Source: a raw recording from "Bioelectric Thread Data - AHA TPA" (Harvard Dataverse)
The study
The authors make fibrin threads seeded with human iPSC-derived cardiomyocytes, meant to carry excitation between pieces of heart tissue, and map them optically under different fabrication and culture conditions.

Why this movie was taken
It is one of repeated, non-independent trials, not chosen for its content. A thread with WTC-GCaMP6f cardiomyocytes and 5% cardiac fibroblasts, in RPMI/B27 (inferred from file names), is filmed with no stimuli on the trigger channel. Four panels show one field. Top: voltage-dye camera (di-4-ANEPPS), raw at left, -dF/F (0-2%) at right; motion and vibration dominate it, so it is not a reliable voltage readout. Bottom: GCaMP6f, raw at left, dF/F (0-32%) at right, brighter when calcium is higher. Channel identities are inferred. Change runs black-purple-orange-pale yellow against a running baseline (2 s top, 4 s bottom), lightly smoothed and damped in dim areas. 409 frames of 20 ms, each averaged from 1 ms frames, cover the whole 8.18 s; 60 µm per original pixel, enlarged 2x. Motion is uncorrected, glow beside tissue may be scattered light, and use of a contraction blocker is not recorded.

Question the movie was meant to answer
Without pacing, does calcium in the thread change, and if so when and where?

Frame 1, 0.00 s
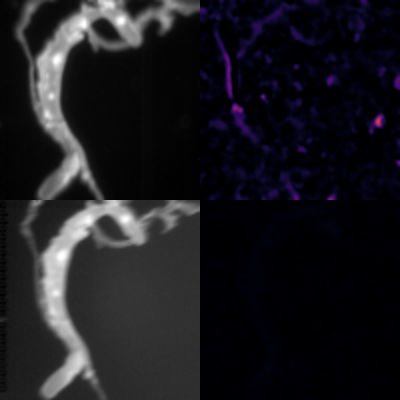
The tissue is a fibrin thread carrying human iPSC-derived cardiomyocytes and a small share of cardiac fibroblasts, and it runs as a thick curved cable with a loop at one end, a fork at the other and a slender strand alongside. In cardiomyocytes generally, an action potential opens L-type calcium channels, the entering calcium releases more from the sarcoplasmic reticulum, and the rise drives contraction until SERCA and the sodium-calcium exchanger clear it. Gap junctions pass excitation from cell to cell, so a well-coupled thread should light up as a travelling front or, at this scale, almost at once. iPSC-derived cardiomyocytes often fire without pacing, and with no stimulus here, any calcium transient would have to arise within the tissue.

At this moment the thread is at or close to its resting calcium level: the GCaMP6f change map is nearly black along its whole length. The bright raw GCaMP6f signal shows where indicator-bearing tissue lies, since it reflects cell density and thickness as well as calcium, and does not itself mean activity. The voltage-dye streaks follow the slender strand and thread edges, and similar spots appear in cell-free bath, so they probably reflect movement or drifting debris and not depolarization. One frame cannot tell a pause between beats from lasting quiescence.

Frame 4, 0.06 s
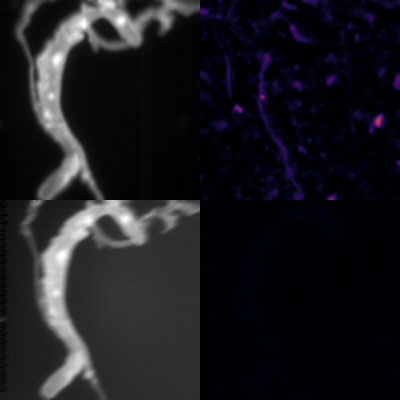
The thread's cardiomyocytes stay at or near resting calcium through these 60 ms: the GCaMP6f change map remains almost black along the cable, loop and fork, so no transient has begun.

What changes is probably the thread's position. In the voltage-dye map, the signal fades from the slender strand and the cable's outer edge while a thin line appears along the inner, concave edge and continues down the thin branch of the fork. Depolarization should involve the thread's full width, whereas a sideways shift alters fluorescence mainly at its borders. Because this map shows fluorescence loss, the switch fits a very slight swing of the cable toward its outer side, too small to see in the raw view.

With no calcium rise, passive sway or vibration is more likely than a new contraction. GCaMP6f reports with some delay, so excitation just starting cannot be excluded until later frames.

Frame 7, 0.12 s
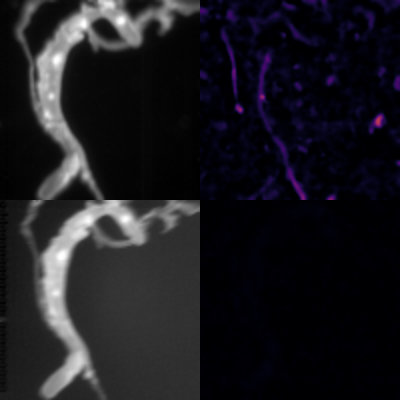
The cardiomyocytes are still at or near resting calcium 120 ms into the recording: the GCaMP6f change map stays almost black along cable, loop and fork, with no local site brightening as a starting point for a beat. That weakens the possibility left open earlier, that excitation had just begun at 0.06 s, since GCaMP6f usually starts to rise within tens of milliseconds of an action potential.

The thread itself probably continues its slight passive swing toward its outer side. The voltage-dye signal on the slender strand returns, but now along the side facing the cable rather than its outer side, while the thin fork branch strengthens and the cable's inner edge persists. Strand, cable and branch losing fluorescence on the same-facing borders fits a shared displacement, whereas depolarization should fill their widths. Vibration or bath flow would explain this without contraction, though the frames cannot identify the source.

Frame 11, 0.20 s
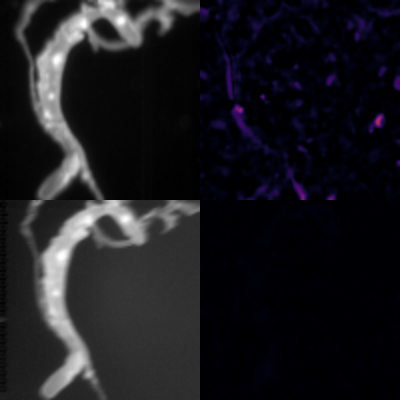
The cardiomyocytes remain at resting calcium through 0.20 s, with the GCaMP6f change map still nearly black from loop to fork, so no beat has started anywhere in view.

The thread, meanwhile, probably swings back the other way. The voltage-dye signal along the cable's inner edge fades by about 0.16 s, then a line appears on the outer edge of the lower cable, and the strand's signal shifts from the side facing the cable to its outer side. This is close to the pattern at 0.00 s but not yet a full return, suggesting a back-and-forth sway of roughly a quarter second and well under a micrometre, though one cycle is too little to establish a rhythm. A contraction would normally follow a calcium rise, so a reversal without one favours passive vibration or bath movement acting on an elastic fibrin thread. The thin fork branch keeps its signal on the same side and only weakens, so it may be moving more slowly or out of step with the cable.

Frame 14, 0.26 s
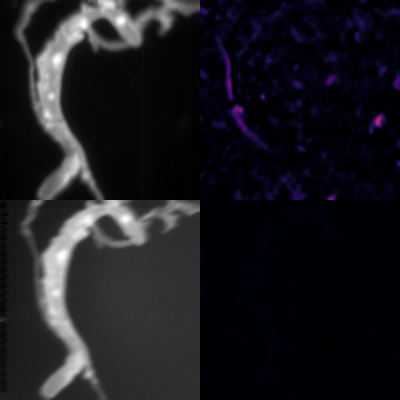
The cardiomyocytes stay at resting calcium through 0.26 s: the GCaMP6f change map remains nearly black along the cable, loop and fork. A quarter second of quiet does not tell us the thread is inexcitable, since spontaneous iPSC-cardiomyocyte beats are often a second or more apart.

The thread probably reaches the concave-side end of its passive swing at about 0.24 s and starts back by 0.26 s. Voltage-dye loss first strengthens along the outer side of the slender strand and the outer edge of the lower cable, then eases slightly. Meanwhile the thin fork branch fades steadily and is almost gone by 0.26 s. Its motion trails the cable's by some 60 ms, as a thinner, differently anchored piece of fibrin might. An activation front passing down the thread could also produce sequential change, but it should cross the tissue's full width and be followed by calcium release; the signal instead stays at the borders, with no calcium rise.

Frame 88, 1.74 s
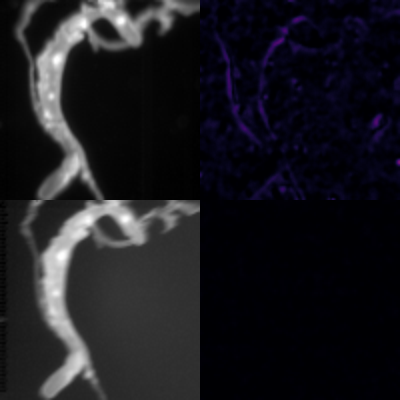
The cardiomyocytes stay at resting calcium all the way from 0.26 to 1.74 s: no part of the cable, loop or fork shows a transient, and the faint uniform GCaMP6f excess present from the start simply dwindles. Spontaneous activity is therefore either slow or absent.

The thread keeps swaying, and the voltage-dye edge pattern of 1.48 s returns at 1.74 s, a cycle of about 0.25 s. The upper, middle and lower cable move together, while the slender strand follows by some 20-40 ms and the thin branch by about 60 ms. That argues against a wave travelling down the cable and fits one elastic body with lighter, differently held pieces trailing it. Excitation repeating at almost 4 Hz would be unusually fast for unpaced iPSC-cardiomyocytes and should raise calcium. Both cable edges losing signal together suggests some twisting or focus shift besides sideways motion.

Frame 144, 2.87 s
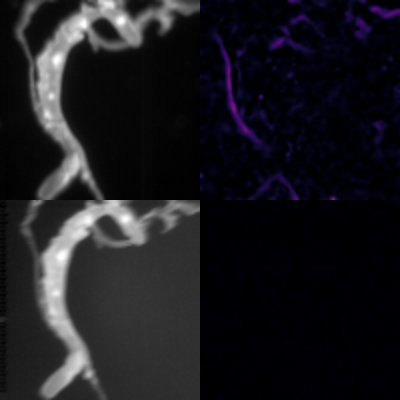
The cardiomyocytes stay at resting calcium from 1.74 to 2.87 s: the GCaMP6f change map remains nearly black from loop to fork throughout, with no transient even at a single site. Nearly three seconds of silence is long for unpaced iPSC-cardiomyocytes; human stem-cell cardiomyocytes on fibrin microthreads beat about once a second in another study [PMC6004416]. Either the pacemaker cells here are slow or little automaticity is left.

The thread's sway continues at about a quarter second per cycle, though smaller than before in the middle of this stretch. Voltage-dye loss moves from the strand's outer side and the outer edge of the lower cable to the inner cable edge, then back, which fits passive side-to-side displacement better than depolarization. The thin branch still trails the cable, by some 40-80 ms. Its signal, which strengthens before the inner cable edge peaks, is probably the late end of the preceding swing.

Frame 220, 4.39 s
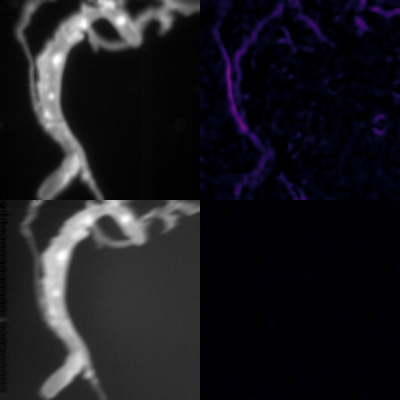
The cardiomyocytes are still at resting calcium at 4.39 s, and no beat came and went since 2.87 s: the GCaMP6f change map stays nearly black along cable, loop and fork throughout, and raw GCaMP6f brightness is steady. A barely visible trace along the outer border of the cable is more likely motion than calcium, because release would fill the tissue's width. More than four seconds of quiescence now points to a very slow pacemaker, or to none firing.

The sway continues at about 0.26 s per cycle. Voltage-dye loss alternates between the inner and outer borders of the cable, with the thick fork branch switching alongside it, so these parts probably move as one elastic body. The slender strand peaks some 40 ms after the cable's inner edge, as a separately held piece of fibrin might. Persistent motion without calcium transients still favours a passive mechanical source over contraction.

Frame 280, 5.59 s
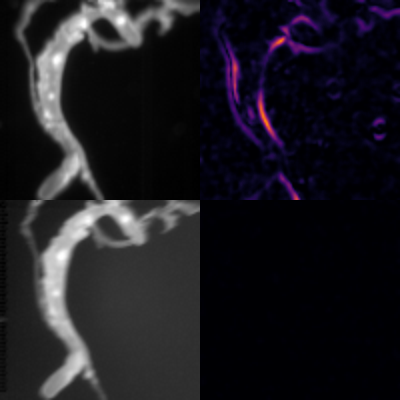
The cardiomyocytes stay at resting calcium through 5.59 s: the GCaMP6f change map is nearly black along cable, loop and fork at every moment since 4.39 s, and raw GCaMP6f brightness is steady. Frequent spontaneous firing is ruled out for this stretch, though a slow or silenced pacemaker remains possible.

The thread's sway grows from about 5.0 s. The cable now swings by more than a micrometre from side to side, further than in any earlier cycle, and each swing takes nearer 0.3 s. Calcium does not rise with it, so stronger vibration or bath movement is the likelier cause than contraction. The cable moves as one piece, and the strand and thin branch still trail it by about 40 and 60 ms. The inner edge near the loop and the loop's rim become strongly marked in the voltage-dye map at 5.59 s although the cable is then close to its mid position. That marking probably comes from a changing reference level in the map and not from depolarization or a larger movement.

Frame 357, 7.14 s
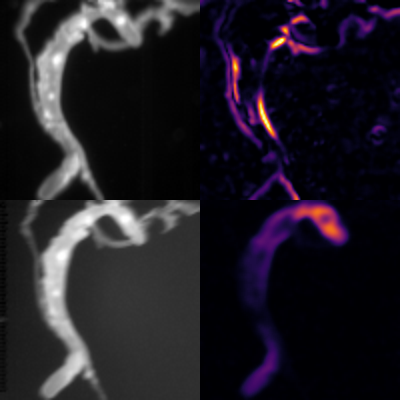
The thread's cardiomyocytes fire without pacing. Calcium first rises at about 6.05 s in a small patch where the lower cable narrows above the fork, and the rise spreads both ways: to the tip of the thick fork branch by about 6.28 s and around to the end of the loop limb by about 6.44 s. Once clear of the narrowing the front runs at roughly 1.5 cm/s, slow for heart tissue, as weak coupling or low sodium current would make it. Voltage-dye fluorescence dips by a few tenths of a percent across the tissue's full width, in the same order and nearly in step, so this is probably the depolarization itself. A twitch of about 3 µm follows, drawing the lower cable toward its concave side, peaking at 6.5-6.7 s and mostly over by 7.1 s.

Calcium peaks at about 6.4 s in the narrowing, 6.65 s in the fork branch and 6.9 s in the loop limb, then falls as SERCA and sodium-calcium exchange clear it, slowed somewhat by indicator kinetics. At 7.14 s the loop limb is still high, mainly because it was activated last; its decay is only a little slower. The narrowing rises by only about 12%, against some 30% in the fork and loop, so it starts the beat with probably few responsive cells. The slender strand shows no clear transient.

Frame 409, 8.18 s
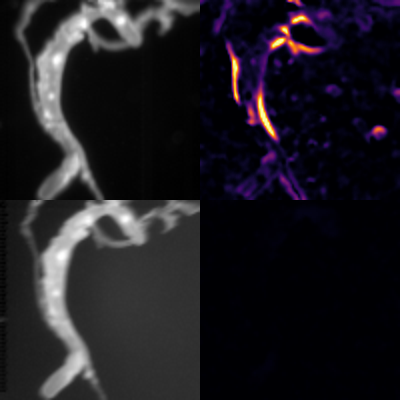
The cardiomyocytes have returned to near-resting calcium, completing the unpaced beat: by 7.92 s the GCaMP6f change map is nearly black again, with only a barely visible remnant of about 1%, mainly in the loop limb, fading further by 8.18 s. The limb that was still high at 7.14 s therefore lost most of its signal within about 0.8 s, so its delayed recovery was temporary and not a lasting calcium overload. No second transient appears by the end, and one beat in view cannot set a firing rate.

The thread has mechanically relaxed too, apart from about a micrometre of remaining shift in the upper cable, and its small sway continues. The voltage-dye edges on the inner cable, loop rim and outer upper cable nonetheless stay strong throughout a sway cycle. The raw dye brightness at these borders is back to about its level before the beat, or above it at the loop, so the marks probably arise because the map's running reference still includes the brighter borders of the twitch. They do not show continued contraction or depolarization.

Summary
The thread is an elastic fibrin cable whose human cardiomyocytes couple excitation to calcium release, contraction and calcium clearance. For the first 6 s the cells stayed at resting calcium while the thread swayed about every quarter second, by under or about a micrometre, probably passively; the sway grew from about 5.0 s. The cells then fired once without pacing. Calcium rose first at about 6.05 s in the narrowing above the fork and spread both ways, reaching the thick fork branch's tip by about 6.28 s and the end of the loop limb by about 6.44 s. It peaked between 6.4 and 6.9 s in the same order and was near rest by 7.92–8.18 s.

The voltage-dye camera saw a small full-width dip that travelled with the calcium front, probably depolarization, and then a twitch of about 3 µm that peaked at 6.5–6.7 s. The strong edges from about 5.55 s and again after 6.8 s probably reflect the 2 s running baseline being shifted by this twitch.

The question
Answered for this recording. Without pacing, calcium changes once, in a beat that starts at about 6.05 s in the narrowing and takes in the cable, thick fork branch and loop limb, but not clearly the slender strand. Away from the narrowing the front runs at roughly 1.5 cm/s at 60 µm per pixel; the logged 12 mm field, if it spans this one view, would double that. Published hiPSC or hPSC tissues conduct faster: about 4 cm/s at day 7 and 24 cm/s at day 21 on fibrin microthreads [PMC6004416], and 9–11 cm/s in monolayers [PMC7844414]. No other transient occurs, so the silent interval before the beat exceeds 6 s; three companion unpaced trials also show a single beat each in about 8 s. The faint GCaMP6f excess at the start is nearly uniform and dwindles over about 2 s, so slow bleaching or baseline settling explains it better than the tail of an earlier beat.

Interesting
1. The beat begins where the thread responds most weakly: the narrowing rises by about 12%, against some 30% in the fork and loop, and the front needs about 0.09 s for its first quarter millimetre toward the fork. A small, partly uncoupled group may escape the electrical load of its neighbours, as when engineered pacemaker tissue drives its neighbours better with less contact [PMC6864514]. The same site can also hinder conduction: in one companion trial the beat began in the cable and the tissue beyond the narrowing fired about 0.35 s late. I am sure of the origin, but only moderately of the cause. Pacing either side of the narrowing, then staining for troponin, connexin 43 and HCN4, would test it.

2. The loop limb kept high calcium after the cable had recovered mainly because it was activated about 0.35 s later; its half-maximal duration (about 0.6–0.7 s against 0.5–0.6 s) is only slightly longer. Whether its clearance is truly slower needs many beats, with and without SERCA inhibition.

3. The full-width dye dip of 0.1–0.4% follows the calcium front region by region and recurs in the companion trials, including the one with the delayed fork. That favours a real voltage signal over motion, with moderate confidence, since early local shortening could look similar. Repeating the mapping with a contraction blocker, or with a ratiometric dye readout, would settle it.

